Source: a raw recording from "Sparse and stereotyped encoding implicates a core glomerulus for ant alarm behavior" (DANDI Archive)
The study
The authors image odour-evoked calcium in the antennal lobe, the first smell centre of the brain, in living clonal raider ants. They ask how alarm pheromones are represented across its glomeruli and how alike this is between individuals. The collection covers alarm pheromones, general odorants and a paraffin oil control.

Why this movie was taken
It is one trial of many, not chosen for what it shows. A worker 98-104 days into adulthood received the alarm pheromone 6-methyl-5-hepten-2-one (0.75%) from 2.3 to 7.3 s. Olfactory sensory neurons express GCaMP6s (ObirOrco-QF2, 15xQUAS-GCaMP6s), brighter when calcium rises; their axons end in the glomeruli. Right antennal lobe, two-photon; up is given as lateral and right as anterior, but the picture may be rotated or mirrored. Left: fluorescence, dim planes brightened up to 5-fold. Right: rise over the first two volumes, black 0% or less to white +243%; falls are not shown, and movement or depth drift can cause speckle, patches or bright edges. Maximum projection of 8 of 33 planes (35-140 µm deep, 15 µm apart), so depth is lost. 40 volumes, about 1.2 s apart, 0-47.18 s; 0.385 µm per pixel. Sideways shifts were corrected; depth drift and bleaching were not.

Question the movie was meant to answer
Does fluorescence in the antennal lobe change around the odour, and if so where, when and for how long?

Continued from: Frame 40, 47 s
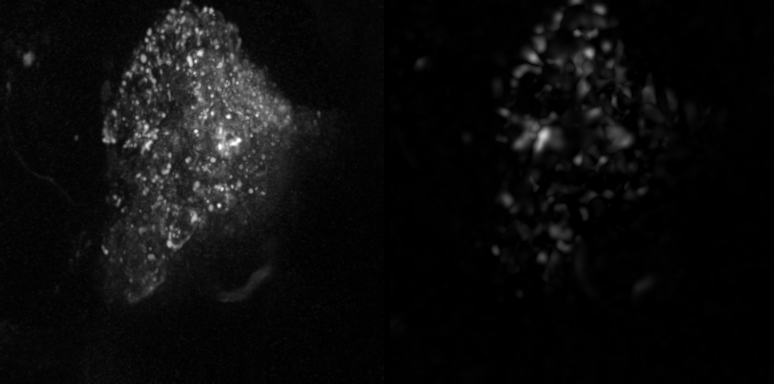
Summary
Olfactory sensory neurons carry odour signals from the antenna to glomeruli in the antennal lobe, where GCaMP6s reports calcium in their terminals. At rest (0 s) these terminals form a dense field of puncta with almost no rise above baseline. After the alarm pheromone arrives (2.3-7.3 s), terminals in one central, glomerulus-sized region, about 8-12 µm across, probably respond: their rise is faint at 6 s, clear at 10 s and reaches an early peak at 11 s. It stays raised, with fluctuations, until about 40 s, nears baseline at 42 s and partly regrows by 46 s. Two neighbouring groups at the probably posterior edge also brighten, less securely. The lobe repeatedly moves in depth, so mottling surges and glomerular profiles come and go. Comparing moments when the tissue lies alike separates the sites. The central rise doubles from 7 to 17 s and is more than halved from 27 to 47 s, so its calcium probably changed. The posterior-edge pair is about equally bright at 27 and 47 s, so much of its variation probably follows tissue position.

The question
Partly. Fluorescence changes around the odour, mainly in the central region and possibly in the posterior-edge pair, while most of the lobe shows no strong, sustained rise. The central response builds from 6 to 11 s and lasts, unevenly, until about 40 s. Its growth between matched positions at 7 and 17 s, and its persistence at 18, 22 and 29 s when mottling is low, support it best. The large peaks at 19 and 38 s are probably exaggerated by depth shifts and reach the display ceiling, so amplitude is uncertain. The pair's onset is unclear, though it persists at 42 s. With a two-volume baseline, no oil control here and much movement, this trial cannot firmly attribute late activity to the pheromone.

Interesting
1. Central calcium outlasts the odour pulse by roughly 30 s. Lingering pheromone, slow receptor deactivation or altered terminal inhibition could sustain it; GCaMP6s decay alone probably cannot. A long tail is not unique to this trial: in another ant given 4-methyl-3-heptanone (3%), one compact site rose from 5 s, peaked near 8-10 s and still held about a third of its peak at 47 s. I am fairly confident of persistence, but not of cause. Test by measuring odour clearance, recording antennal spikes and interleaving paraffin oil trials.

2. The two posterior-edge groups stay adjacent but trade the lead, with the inner group's brightest terminals ahead at 27 and 47 s, when the tissue lay in much the same position. That favours one or two glomeruli cut differently by movement over independent activity, although the pair's persistence at 42 s leaves some raised calcium possible. Confidence is low. Finer depth sampling with a calcium-insensitive red reference, then repeated trials, would separate these.

3. The lobe shifts repeatedly, most strongly from about 10 s, including a flattened tip at 33 and 38 s. Muscle or antennal movements, perhaps part of alarm arousal, could pull it. Tissue also shifted in single alarm-pheromone trials from two other ants and much less, until late, in one ethanol trial from a third, but so few trials in different ants make a link to alarm odour a guess. Film the antennae and mouthparts during imaging and compare movement before odour and during paraffin oil trials.

